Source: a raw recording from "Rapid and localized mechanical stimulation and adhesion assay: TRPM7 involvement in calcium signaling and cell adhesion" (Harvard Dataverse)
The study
The authors vibrate the gel beside single human umbilical vein endothelial cells (HUVECs) with a glass probe and image calcium. One series varies the gel coating; another compares TRPM7 siRNA with non-targeting siRNA. Adhesion is measured separately.

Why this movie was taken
It is one of many single-field recordings, collected to compare conditions, and was not chosen for what it shows. NORMAL is read as the full-coating control: 20 kPa polyacrylamide, Sulfo-SANPAH-activated and fibronectin-coated, no siRNA, 37 °C. Left: DIC. Right: same field, YPet/ECFP ratio of the Cameleon calcium sensor (higher = more calcium). Log colours: blue ≤1.5, cyan 2.0, green 2.7, yellow 3.7, red ≥5. Brightness follows sensor fluorescence; colour in dim areas is unreliable. 40x widefield, pixel about 0.4 µm (inferred). The 17 frames are unevenly spaced: 0, 30, 60, 90, 120, 219, 225, 234, 244, 253, 264, 294, 324, 354, 384, 414, 444 s. The stimulus falls in the unfilmed gap between frames 5 and 6. Per the paper, the probe is set 6 µm from the cell edge, vibrated briefly (about 207 Hz) and lifted; its position is not logged. Fluorescence is smoothed and background-subtracted, without bleach or drift correction.

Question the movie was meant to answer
Does calcium in the cell differ before and after the local vibration, and if so, when and where?

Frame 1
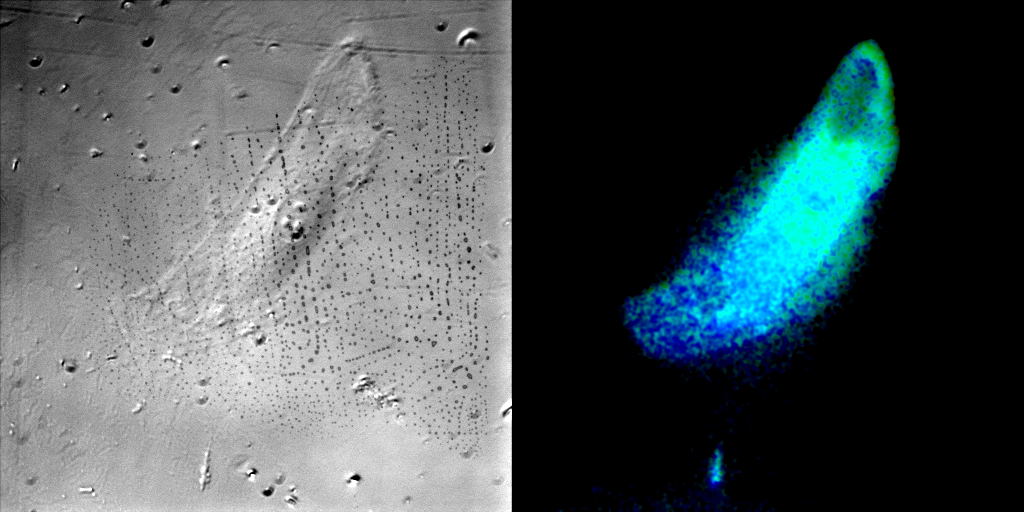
This is a single endothelial cell with no touching neighbour, so no other cell can pass it calcium or IP3 through gap junctions. Integrins bind the fibronectin coating and link through focal adhesions to actin, the path by which gel vibration should pull on the cell. In endothelial cells generally, cytosolic calcium is held near 100 nM by pumps that push it out or into the ER. Membrane tension or adhesion force can open channels (TRPM7 is the candidate here), and IP3 receptors can amplify the entry by releasing ER calcium. Cameleon reports this because calcium-bound calmodulin wraps its M13 peptide, raising FRET from ECFP to YPet. The experiment asks whether force delivered through the substrate starts such a signal.

The cell now appears to be at rest: it is spread and elongated, its nucleus sits in the thick middle as a round outline holding a few bumps that are probably nucleoli, and the well-lit body reads near 2 with no hot spot or wave front. The ratio falls to about 1.7 at the broad end. That could be a real resting gradient, but thin cytoplasm holds little sensor, so background error is as likely. The mottled margins and the sensor-poor patch near the tapered end are unreliable for the same reason. One frame cannot show whether this baseline is steady.

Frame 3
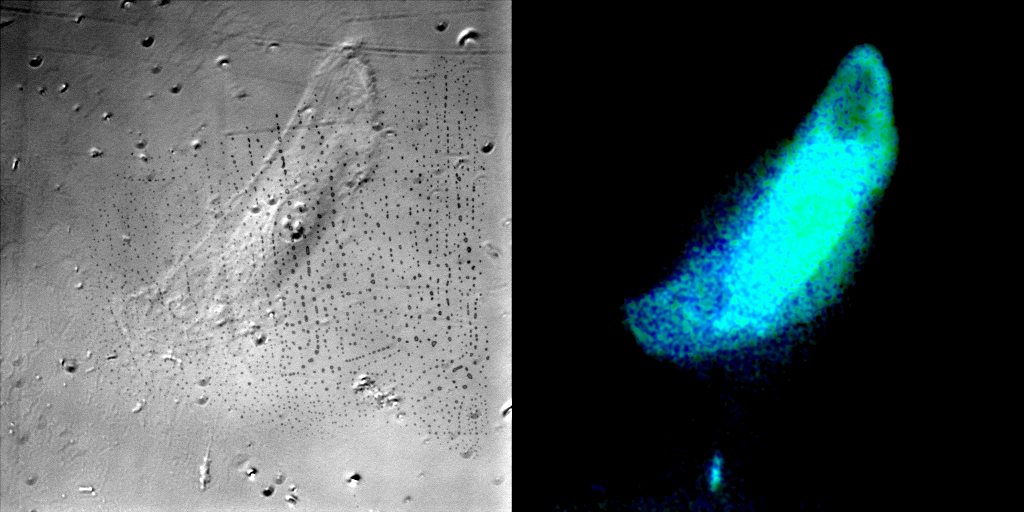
The cell is unstimulated but not static: its tapered end is already pulling in. That tip draws back by about 1.5 µm in the first minute in both DIC and fluorescence, while the nucleus and the gel debris stay in place. Actomyosin is probably shortening this end as adhesions there slip or release, as in ordinary tail retraction.

Calcium gives no matching signal. The Cameleon ratio climbs from about 1.7 to 1.8 at the thin broad end, but by less than 0.05 in the thick body, which stays just above 2. Most of this comes in the first half minute, with no initiation site or travelling front. A spontaneous IP3-driven release would more likely start locally and rise further. Because the shift is largest where sensor is scarcest, and the faint fluorescent speck off the cell shifts the same way, a changing background is a likelier cause than calcium, and uneven bleaching of ECFP and YPet is another. Any later response must exceed this drift.

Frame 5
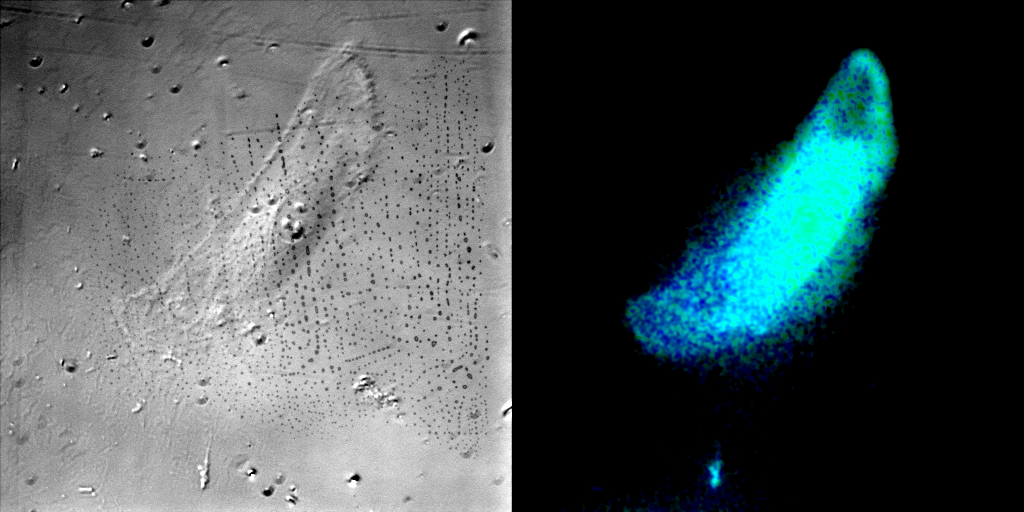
The cell keeps its calcium steady through the last frame before the stimulus (120 s on the acquisition times), while its tapered end goes on retracting. The Cameleon ratio over the thick body stays just above 2, so the slight early rise has levelled off and did not build into a spontaneous transient. No hot spot or wave appears, though a brief local puff between frames would be missed. Leak and pump activity are probably close to balanced, with IP3-driven release quiet.

The tapered tip draws in by roughly another 2 µm in this minute, about 3.5 µm since the start, with no matching movement of the nucleus or the gel debris. The withdrawal is therefore the cell's own, begins without any vibration, and needs no detectable rise in calcium there; contractile tension pulling on weakening adhesions is the probable cause.

The ratio still reads slightly lower along one thin flank and toward the broad end, so the resting gradient has not disappeared, and little sensor there makes background error a likely cause. The body, near 2, is the safest baseline for judging the vibration.

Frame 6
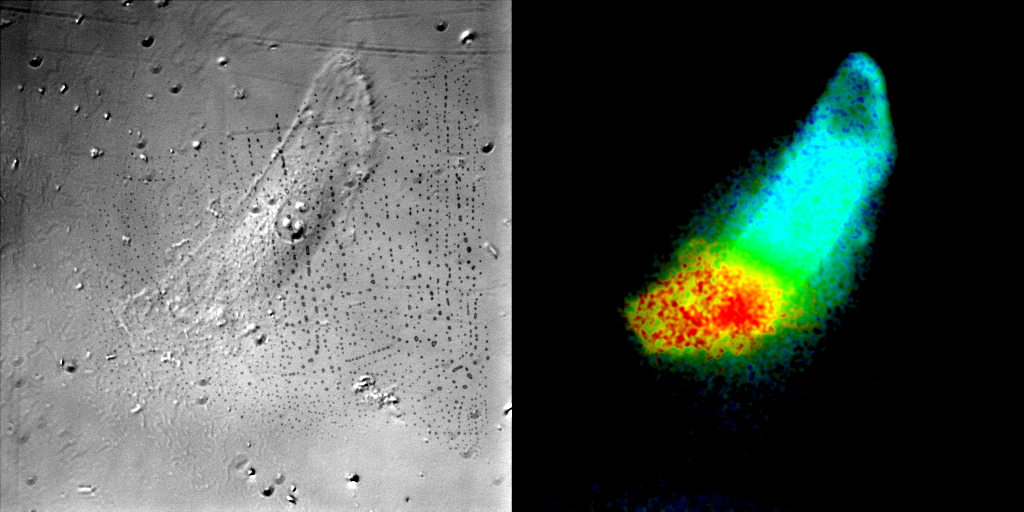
The cell has launched a strong but local calcium signal, caught in the first frame after the vibration (219 s acquisition time). The Cameleon ratio at the broad end jumps from about 1.8 to about 4, and to nearly 5 in the hottest patch, which lies in thicker cytoplasm where the sensor signal is reliable. The rise falls off over roughly 25 µm and ends about at the nucleus; the middle and tapered end stay near 2. That contrast far exceeds the earlier drift, and bleaching would not spare half a cell.

Calcium probably entered or was released at the broad end. In the same group's earlier HUVEC vibration experiments, responses needed external calcium, a fifth of control cells answered only near the probe, and blocking PLC or emptying the ER made local responses the majority [PMC3203865]. Entry through stretch-sensitive channels without a spreading ER release would fit here, but one frame cannot separate a confined domain from a wave caught advancing. The off-cell speck beyond this end has vanished in both views, hinting that the probe disturbed the gel there.

The cell keeps its overall shape and its sensor, arguing against gross rupture, though a small membrane leak remains possible. Short curled ridges have appeared along one flank; they look like membrane ruffles or lifted edge.

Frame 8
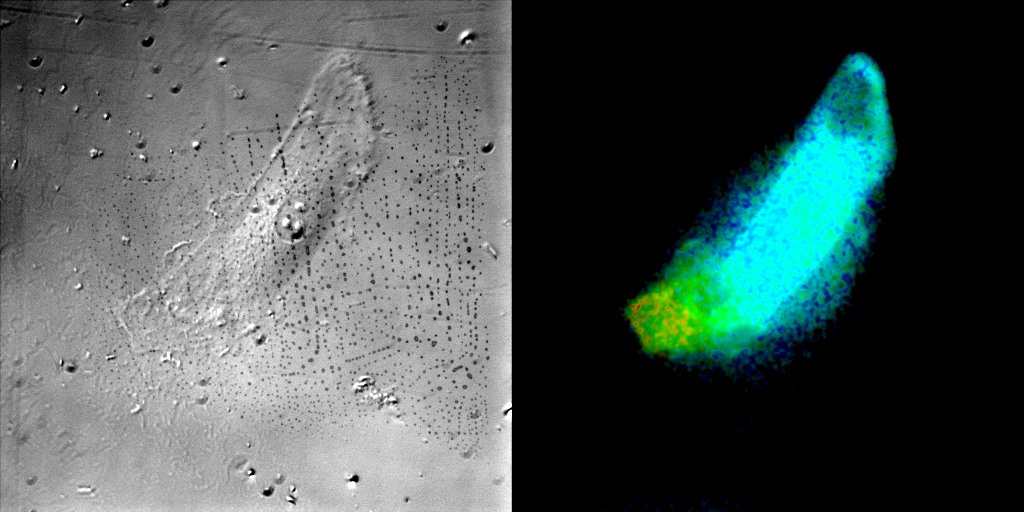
The cell is already clearing its calcium: over about 15 s (219 to 234 s acquisition time), the elevated zone shrinks back toward the outer tip of the broad end. In the first 6 s the Cameleon ratio falls from near 5 to about 4 in the thick cytoplasm by the border. The border then retreats faster, roughly 30 µm in total, leaving only the tip at about 3-3.5. The middle stays near 2, so the border was not an advancing wave front and the calcium is not simply spreading through the body.

Plasma-membrane and ER pumps (PMCA and SERCA) probably now outpace entry and release, with buffers limiting spread. Any IP3-driven release did not regenerate through the middle. The lingering tip signal may reflect residual entry near the stimulus or slower local clearance, though the tip's thin cytoplasm makes its exact ratio less certain. Recovery this quick, with the outline intact, argues against a lasting membrane tear; one that resealed within seconds remains possible.

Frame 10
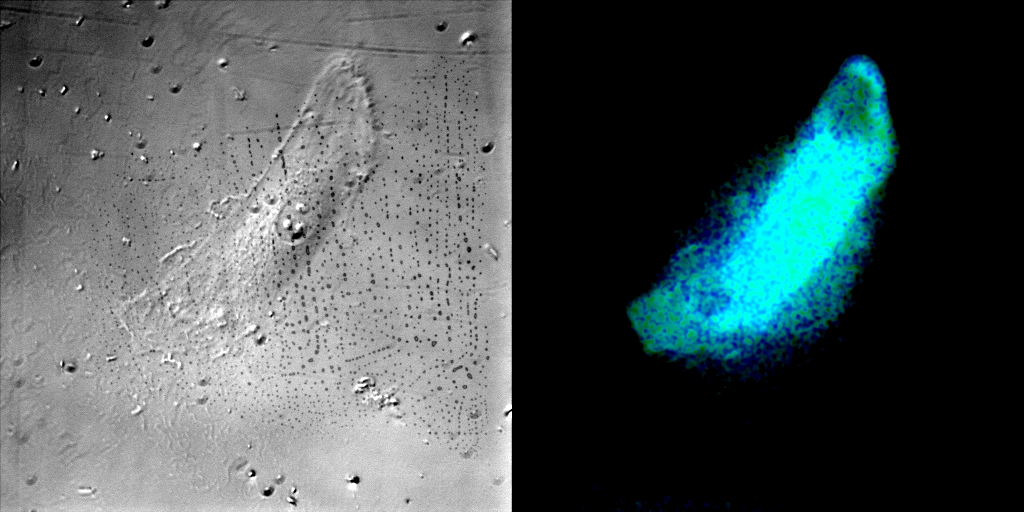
The cell has almost finished clearing its calcium, and the outer tip of the broad end, the last elevated region, falls close to its resting range. Most of this drop happens in the first 10 s (234 to 244 s acquisition time), when the Cameleon ratio there goes from about 3.1 to roughly 2.2. By 253 s it reads about 2.0, still some 0.2 above the tip's prestimulus value, though this dim region is uncertain. The tip's delay was therefore brief, and whatever entry or release fed it has probably stopped or dropped close to what PMCA and SERCA can remove.

Just inside the tip, the recently responding cytoplasm is back at about 1.9, its own prestimulus value, by 244 s and stays there at 253 s. It shows no clear undershoot, so these frames give no sign of pumps still running above their resting rate. The middle shows no delayed wave, so the response remained local in the filmed frames.

The ridge along the flank near the broad end lengthens and changes shape, as a membrane ruffle would, although a folded or lifted edge could look similar. The tapered end moves by well under 1 µm, so calcium recovery has no obvious counterpart in contraction there.

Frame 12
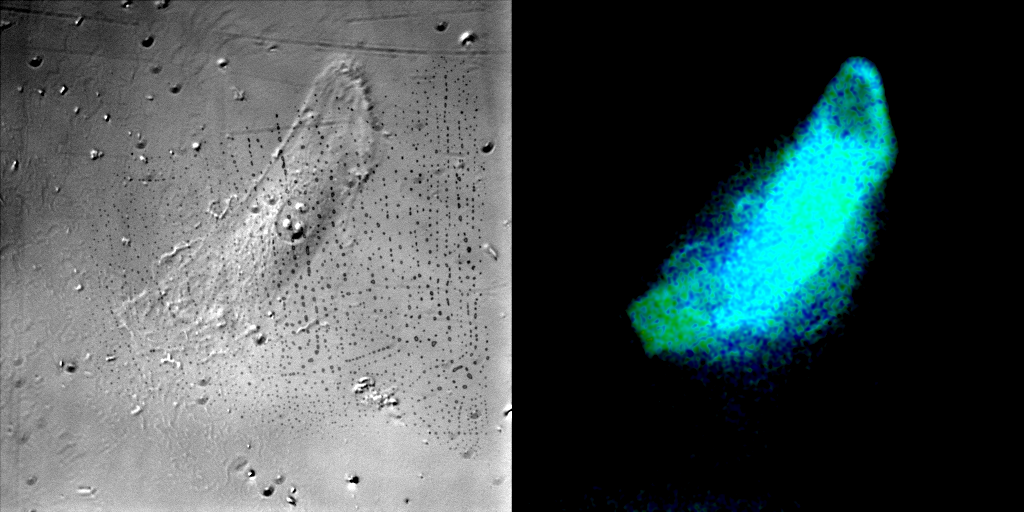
The cell may be starting a second, much weaker calcium rise at the outer tip of the broad end, where the first signal lingered longest. The tip changes little by 264 s (acquisition time), but by 294 s its average Cameleon ratio climbs from about 2.0 to 2.25, with patches near 2.5, and the raised area reaches slightly inward. The body stays near 2 and equally dim flanks change by only about 0.05, so no general rise in calcium or whole-cell bleaching trend explains it.

If real, it shows that the balance at the tip had not settled. Stretched channels may have reopened, IP3 receptors may be releasing calcium again, or emptied ER may be drawing calcium in through store-operated channels, as known in endothelial cells; the ratio cannot tell these apart. It could also be spontaneous and unrelated to the vibration. The tip is dim, so a local background or focus shift could still contribute to this small change.

The flank ridges persist and change form, and a short ridge shows on the opposite flank too. Together with slow withdrawal of the tapered tip, by roughly 1 µm since 253 s, this suggests an edge that is still remodelling while the broad tip stays attached.

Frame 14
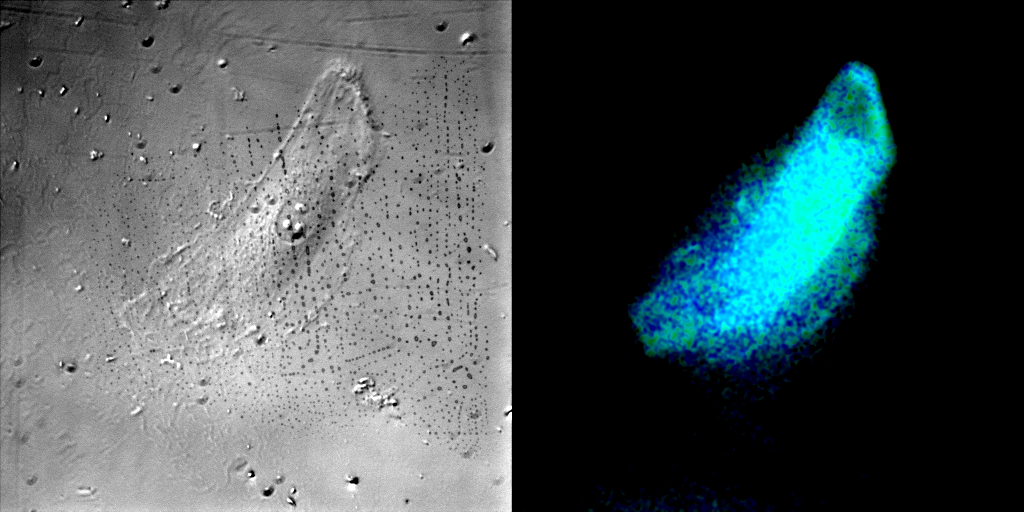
The cell ends its second, weak calcium rise at the broad tip without building it into a wave. At 324 s (acquisition time) the tip's Cameleon ratio still averages about 2.2, with patches near 2.6, and the adjoining thicker cytoplasm is up by about 0.1. By 354 s the tip is back near 1.85, close to its prestimulus value, while the thick body stays near 2 throughout.

The rise lasted across two frames, reached slightly into better-lit cytoplasm, and spared the equally dim patch near the tapered end. It also survived a change of focus between those frames, so an optical cause is less likely, though not excluded. If real, it was far weaker than the first signal, suggesting a brief imbalance between local entry or release and pumping. Its decline argues against sustained store-operated entry; a short bout of entry or a small IP3-driven release would fit.

The cell's edge is active meanwhile. A ridge now runs for tens of micrometres along the flank opposite the first ridges and changes form between frames, like a ruffle. The tapered tip draws in by another 1-2 µm, so contraction or adhesion release continues there without a matching calcium rise.

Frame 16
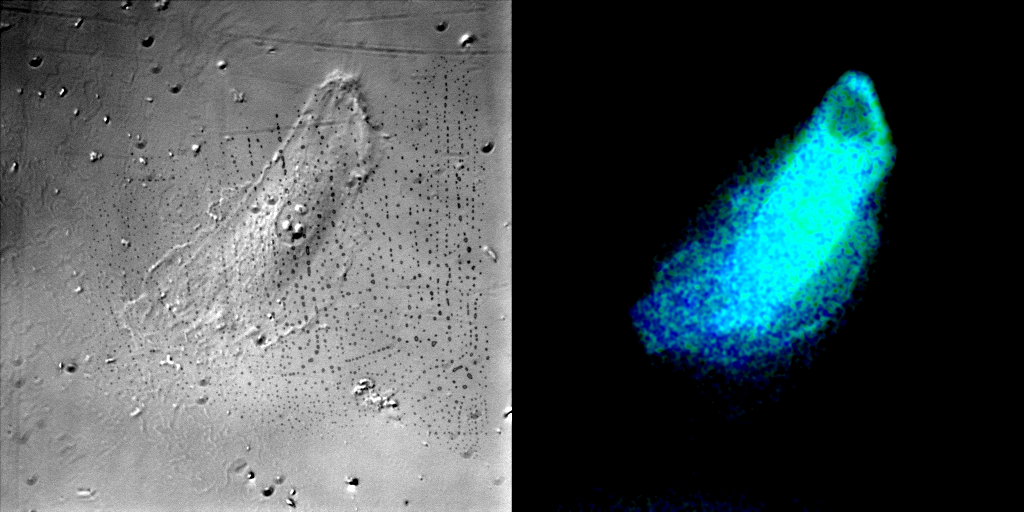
The cell pulls in its tapered end faster, opposite the end that gave the main calcium response, without a new calcium signal. In both DIC and fluorescence this tip draws back by roughly 3 µm over 60 s (354 to 414 s acquisition time), about twice its average pace in the preceding minutes, while gel debris and the nucleus move by well under 1 µm. The tip crumples into a bright, ridged edge in DIC. Cytoplasm around the sensor-poor patch fills in as the patch becomes rounder, as if the shortening end were bunching up. Actomyosin tension is probably pulling against slipping or releasing adhesions there.

The Cameleon ratio in the thick body stays near 2, and the retracting end shows no clear rise, so local calcium activation of myosin is not evident. Retraction was under way before the vibration, so ordinary tail retraction is the simplest explanation; whether the vibration helped it speed up cannot be told from one cell.

The broad tip drifts slightly below its earlier value in dim cytoplasm, with no third rise, so its weak second signal was not sustained. Ridges on both flanks persist, so the edge remains active there.

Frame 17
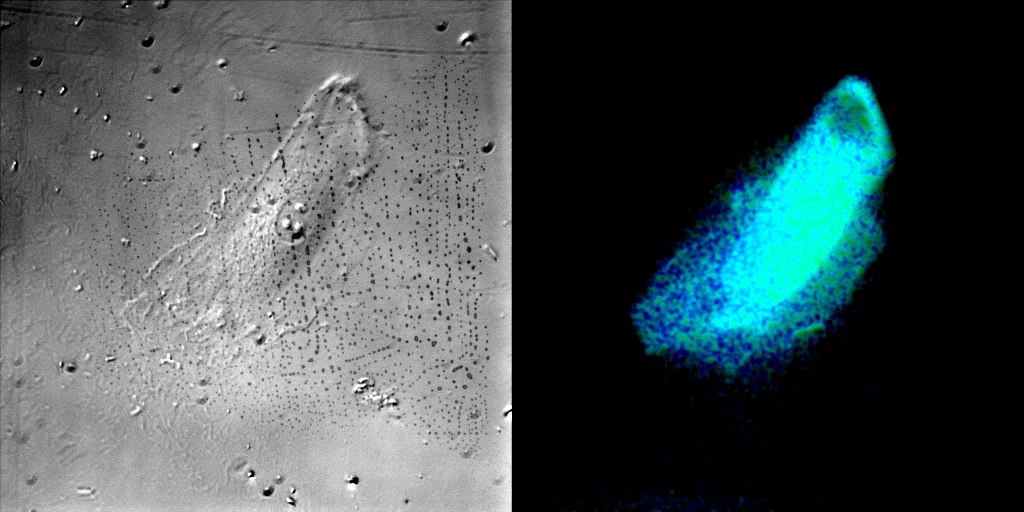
The cell finishes the recording with calcium near rest while its tapered end keeps pulling in. That tip withdraws roughly another 1.5-2 µm in both DIC and fluorescence, about as fast as before or slightly faster, and the sensor-poor patch becomes shorter and narrower behind it. Actomyosin is probably still shortening this end as its adhesions slip. The Cameleon ratio there shows no clear rise, so a calcium trigger remains unsupported.

The thick body stays just above 2, and the broad tip returns to about 1.8, its prestimulus value. A thin ridge on the flank stands out in fluorescence and coincides with a curled ridge in DIC. It is therefore a real fold or ruffle of membrane rather than a focus effect alone, but its slightly higher ratio comes from a dim, narrow strip and does not show local calcium entry.

Calcium therefore did differ after the vibration: a strong rise confined to the broad end at 219 s, mostly cleared by 244 s, then a weak, uncertain tip rise at 294-324 s. Its onset was unfilmed, and this cell alone cannot identify the channel or show that force passed through integrins.

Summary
In endothelial cells generally, pumps keep resting calcium low. Gel movement can load integrins and actin, and the tension may open channels whose calcium entry IP3 receptors can amplify. Here the lone cell's body rested near a Cameleon ratio of 2 from 0 to 120 s, apart from a slight early upward drift that was largest in thin, dim cytoplasm. At 219 s, the first frame after the vibration, its broad end read about 4, nearly 5 in the hottest patch, while its middle and tapered end stayed near 2. The high region shrank toward the broad tip by 234 s and was nearly gone by 244 s, probably through PMCA and SERCA pumping. A weak, uncertain rise, from about 2.0 to 2.25, followed at that tip at 294-324 s and faded by 354 s.

The tapered end withdrew through the whole recording, about 13 µm by 444 s. It had moved 3.5 µm before the vibration and went fastest after 354 s. Ruffle-like ridges appeared along one flank by 219 s and later along the other.

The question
Yes: calcium differed after the vibration, strongly but briefly, and only in the broad end. The five frames at 0-120 s give the baseline; 219 s shows the rise; 225-244 s show recovery. The tip rise at 294-324 s is possible but dim. By 444 s the body and the tip were at baseline.

The movie answers clearly whether and where calcium differed among filmed frames, but only partly when. Onset, true peak and any earlier wave fall in the 120-219 s gap. Changed gel debris beyond the broad end fits a probe nearby, but its position is unlogged. The pattern fits the local response that the same group saw in a fifth of control HUVECs, and in most cells once PLC or ER calcium stores were disabled [PMC3203865].

Other recordings in this set urge caution about cause. A fully coated cell in the same dish flared locally at 30 s, before any vibration, and showed no response after it. A cell on uncoated gel responded throughout its body. One cell without an unvibrated control cannot prove cause, identify the channel or show that fibronectin carried the force.

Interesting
1. The tapered end retracts before and after the stimulus, at 1-2 µm per minute until about 354 s and about 3 µm per minute afterwards, without a clear local calcium rise. This suggests ongoing tail retraction by Rho-kinase-driven myosin and adhesion release. The movement is fairly certain, the mechanism a guess, and a link between the late acceleration and vibration unproven. Test: image paxillin and myosin light chain with and without Y-27632, in vibrated and unvibrated cells.

2. Curled membrane ridges first appear along one flank in the 120-219 s gap, lengthen by 253 s, and are joined by a long ridge on the other flank by 324 s; both persist and change form. They could be Rac-driven ruffles or edges lifting from the gel. I am fairly sure they are new, since they remain visible at 324 s when focus is again close to the prestimulus frames, but a link to vibration or calcium is unproven. Test: film actin and a Rac sensor, with sham probing and calcium chelation.

3. The calcium signal ended over about 25 µm beside the nucleus, and this border retreated toward the tip by about 30 µm in 15 s rather than advancing. Strong local clearance, poorly excitable ER or a barrier of nucleus and packed organelles could confine it. I am confident of the retreat, not the cause. Test: image faster through the stimulus, remove external calcium, block IP3 receptors or SERCA, and uncage IP3 in each half.

